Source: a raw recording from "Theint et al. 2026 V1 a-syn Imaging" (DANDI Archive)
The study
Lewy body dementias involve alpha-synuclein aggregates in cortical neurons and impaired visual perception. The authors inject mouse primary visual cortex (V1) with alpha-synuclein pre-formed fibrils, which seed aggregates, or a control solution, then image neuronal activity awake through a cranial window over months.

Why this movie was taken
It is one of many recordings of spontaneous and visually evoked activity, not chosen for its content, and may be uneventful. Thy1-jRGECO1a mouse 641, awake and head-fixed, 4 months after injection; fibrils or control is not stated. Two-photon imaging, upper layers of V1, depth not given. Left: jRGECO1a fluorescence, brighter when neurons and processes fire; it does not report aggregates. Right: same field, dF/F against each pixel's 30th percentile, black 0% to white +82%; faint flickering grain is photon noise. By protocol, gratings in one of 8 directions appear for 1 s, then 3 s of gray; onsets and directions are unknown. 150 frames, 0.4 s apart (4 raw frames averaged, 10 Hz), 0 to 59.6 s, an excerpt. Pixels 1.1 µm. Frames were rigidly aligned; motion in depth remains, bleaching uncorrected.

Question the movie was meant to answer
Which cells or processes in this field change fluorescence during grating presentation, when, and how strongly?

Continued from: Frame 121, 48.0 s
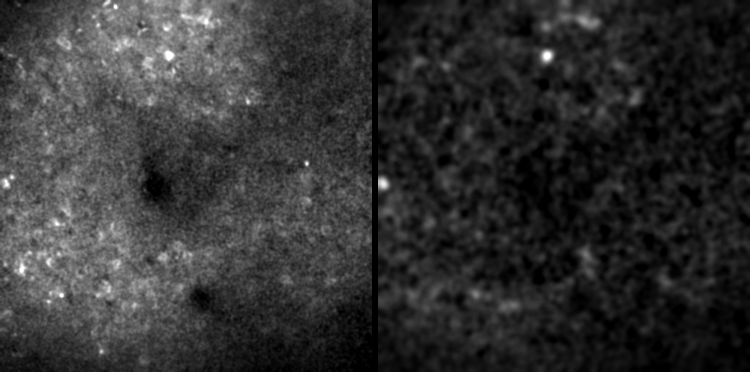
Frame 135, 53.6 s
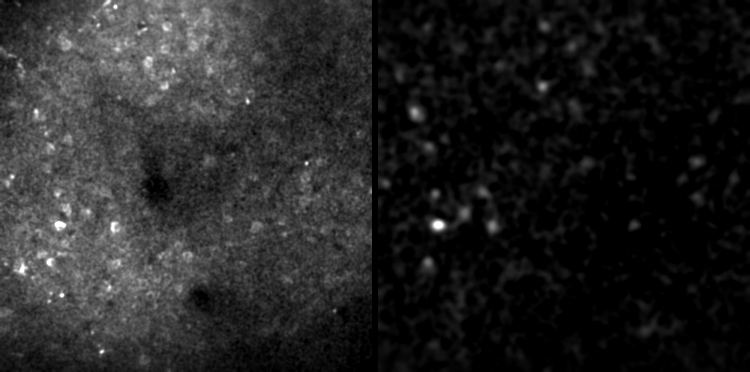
V1 enters its longest active stretch, with neuropil high from 48.8 to 53.2 s and several neurons on the lower group's side firing for seconds. The deep low that normally follows a grating response is missing at 50.4-50.8 s, and the steady puncta dim by up to 15% around 49.2 s and less at 52.8 s, so the mouse was probably moving, and running or arousal may have raised activity.

Grating responses continue within it. At 49.2-50.0 s the ringed neuron near the lower group fires on schedule and a vessel-side cell climbs to about 75%, fading by 50.8 s; the latter also responded, weakly, at 18.0 s, 32 s earlier. At 53.2 s the ringed neuron fires again, with an upper-patch cell.

Two other somata behave differently. One stays near 100% dF/F from 50.4 to 52.0 s, then declines over two frames, as calcium does when repeated spiking slows. The other, raised at 48.8 s but weak at 50.0 s, is strong from 50.4 to 53.6 s, even as neuropil falls. Such long signals outlast a 1 s grating, so persistent firing is likely. Near the upper patch, another soma stays raised from 50.0 to 51.6 s.

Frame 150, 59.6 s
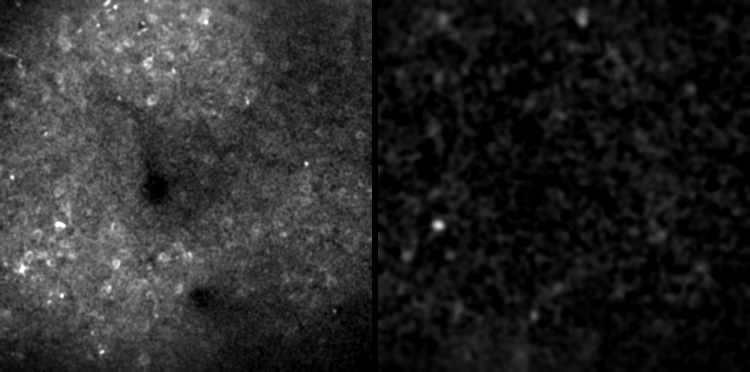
One pyramidal neuron in the lower group probably spikes repeatedly. The cell strong at 53.6 s stays high to 55.2 s while V1 around it falls almost silent at 54.4 s, the low that follows a grating response, then declines to a faint signal by 56.8-57.2 s. It recovers slightly at 57.6 s, fills in near the top of the dF/F scale at 58.4 s and weakens by 59.6 s. Its bright core stays visible and the steady puncta are constant, so sustained firing, calcium clearance and a new burst explain this better than altered focus. Its bursts do not follow the 4 s cycle.

A small neighbour stays modestly raised from 54.4 to 56.8 s. Neuropil rises diffusely at 56.8 s, mostly on the far side. At 57.2-58.0 s the ringed neuron near the lower group, the far-side soma that led at 33.2 and 45.2 s and upper-patch cells brighten, and they are quiet by 58.4 s. The first two, and one of the upper-patch cells, also fired at 25.2 s, 32 s earlier, so this is very probably the response to a repeated grating direction, although the direction itself is unknown.

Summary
Excitatory neurons in V1 combine visual input with ongoing and arousal-related activity. Their spikes admit calcium, which brightens jRGECO1a and clears within a few hundred milliseconds (half-decay 0.11-0.18 s in Thy1-jRGECO1a lines; PMC6181368). Here scattered somata fire in small sets that recur on the 4 s trial cycle, mixed with firing between trials.

Responses come at 1.2-2.0 s and every 4 s after. The clearest cell, a ringed neuron between the central vessel and lower group, fires in 11 of 15 of these windows (including 17.6, 25.2 and 37.2 s). A far-side soma fires strongly at 13.2, 33.2 and 45.2 s. Neuropil also follows the cycle, swinging by about 10%: it peaks near the start of the response, is lowest just after it (as at 18.4 and 42.4 s) and recovers during gray. Strong bursts at 16.4, 28.0, 36.8, 43.2 and 47.2 s fall between responses. From 48.8 to 53.2 s activity stays high, perhaps with running.

Small steady puncta change little, so movement explains few events; it may matter at 4.0-4.4, 22.0, 48.0-49.2 and 52.8 s. I saw no clear bleaching.

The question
Largely yes, although stimulus times had to be inferred. About a third of the brightest spots lock to the 4 s cycle, against about 1% in two spontaneous recordings of this mouse. Which cells fire is specific to the trial: the pattern matches best 32 s, or eight trials, later (1.2 and 33.2 s, 13.2 and 45.2 s, 25.2 and 57.2 s), and only in the 1.2-2.0 s part of the cycle. That fits eight directions in fixed order, each evoking a tuned response about as long as the 1 s grating. The ringed neuron rises by about 45-60%; the far-side soma exceeds 100%, above the +82% display limit; many cells rise 30-50%. Exact onsets and the directions themselves remain unknown. Nor can this movie show an effect of synuclein, since treatment is unstated.

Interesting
1. Sets of cells also resemble each other 12 and 20 s apart (three and five trials), more than at most other intervals. These may be opposite directions of one orientation. I am confident of the recurrence, less so of that reading. The stimulus log would settle it.

2. Neuropil falls while tuned somata fire and bottoms out after them. Steady puncta argue against laser power or focus, and the fall scales with local brightness, unlike leaked screen light. In other V1 work neuropil responds reliably to gratings (PMC5519560), so this fall could reflect inhibition or the end of gray-screen activity. I am confident of the rhythm, not its cause. Stimulus-aligned averages with pupil and running records would help.

3. One lower-group neuron stays active from about 50.4 to 55.6 s and bursts again at 58.4 s, out of step with the gratings. It may receive persistent drive or be unusually excitable. I am fairly sure of repeated spiking, not of any link to pathology. Comparing fibril and control mice over many trials would test this.

